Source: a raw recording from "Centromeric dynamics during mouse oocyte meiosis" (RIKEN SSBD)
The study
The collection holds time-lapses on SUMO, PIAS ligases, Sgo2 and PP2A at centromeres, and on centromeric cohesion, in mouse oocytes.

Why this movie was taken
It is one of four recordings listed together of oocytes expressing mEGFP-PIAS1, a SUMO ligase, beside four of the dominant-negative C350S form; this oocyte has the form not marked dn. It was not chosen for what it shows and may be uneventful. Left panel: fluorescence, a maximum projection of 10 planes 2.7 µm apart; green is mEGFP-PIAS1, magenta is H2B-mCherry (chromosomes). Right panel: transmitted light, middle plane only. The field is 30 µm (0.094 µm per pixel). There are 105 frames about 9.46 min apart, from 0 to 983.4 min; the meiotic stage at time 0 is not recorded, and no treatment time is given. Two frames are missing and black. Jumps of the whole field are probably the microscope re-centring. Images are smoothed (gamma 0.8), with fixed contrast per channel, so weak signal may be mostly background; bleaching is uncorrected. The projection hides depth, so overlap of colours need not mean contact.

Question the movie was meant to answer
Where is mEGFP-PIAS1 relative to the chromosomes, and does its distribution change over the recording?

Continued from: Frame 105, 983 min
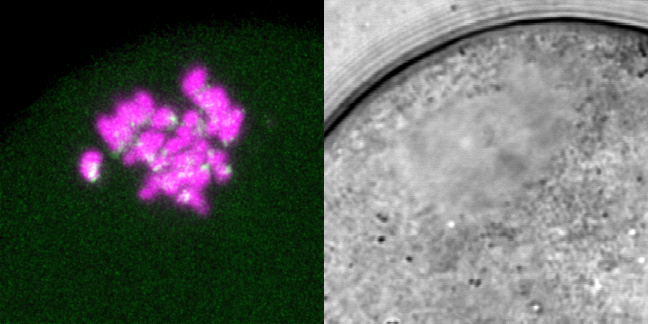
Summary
Oocyte meiosis segregates homologues first and keeps sister chromatids joined for a second division. Cdk1, spindle microtubules and staged cohesin cleavage drive this in other work; none is labelled here. The germinal vesicle broke down at 19–28 min, and chromatin condensed into about 20 bivalents by 57–142 min, arranged as a prometaphase belt. Stretched bivalents and a common axis emerged from 199 min, spindle streaks were clear by 236–246 min, and a broad metaphase I plate formed by 350 min. The spindle turned by 70–80° between 350 and 397 min, though the whole oocyte may have rolled. Homologues parted at 530–548 min, implying loss of arm cohesion, and a polar body was nearly separated by 596 min. The retained dyads stayed condensed, scattered by 643 min without re-forming a nucleus, and moved between parallel rods, rosette and clumps until 983 min. No stable metaphase II plate or anaphase II was seen. PIAS1 was on chromatin at the start, left at nuclear breakdown, and returned in two steps: a weak coat in metaphase I, then bright foci on the retained dyads.

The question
Largely answered for this oocyte. At 0 min mEGFP-PIAS1 was nuclear and followed the chromatin; it was gone by 28 min. A cytoplasmic haze then rose steadily, probably newly made protein, with no clear chromosomal excess through 274 min. A diffuse excess over the bivalents grew from about 1.2 times the nearby haze at 350 min to 1.6 times at 520 min, before anaphase. At 548 min the polar-body dyads had weak foci, and their signal then fell. Bright foci were seen beside or over the oocyte's dyads from 596 min; their onset is hidden because that set was mostly outside the field. The excess fell to about a third by 719–804 min and recovered from 813 min, without a matching change in H2B sharpness. Foci between lobes or at inward-facing ends suggest pericentromeres, but no centromere marker confirms this. In a sibling oocyte not seen to divide, foci formed at about 480–500 min, so anaphase itself is probably not required; time, protein level and meiotic stage remain linked. Another mEGFP-PIAS1 oocyte showed only the diffuse coat, so foci are not universal.

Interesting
1. An H2B-free PIAS1 bar between the separated chromosome sets became a ring (558–596 min), and a similar patch appeared between sets in a dividing sibling. The C. elegans PIAS orthologue also collects between separating homologues [PMC6679583], so PIAS1 may join the midzone and midbody. Fairly sure of the site, unsure of function. Test: image tubulin and SUMO, with mEGFP-only and uninjected controls.

2. PIAS1 foci dipped in early meiosis II and returned. A sibling that divided showed a similar dip, deepest near 700–740 min, whereas the one not seen to divide showed no comparable dip. In one C350S oocyte that divided, chromosomes never exceeded the haze. Recruitment may be tuned by cell-cycle kinases and may need ligase activity, or expression may differ. Moderate confidence in the dip, low in cause. Test: match expression levels, photobleach foci, and inhibit or sustain Cdk1.

3. The oocyte lacked a stable plate about 7 h after anaphase I; a PIAS1-bearing thread reached an outlying chromosome at 643 min and others lay apart at 823–842 and 983 min. Similar stretched threads occur in two sibling mEGFP-PIAS1 oocytes. Centromeric cohesion or kinetochore attachment could be weakened, perhaps by PIAS1 expression or imaging. Moderately sure of poor alignment, low confidence in cause. Test: compare uninjected and C350S oocytes, using centromere, cohesin and Sgo2 labels and chromosome spreads.

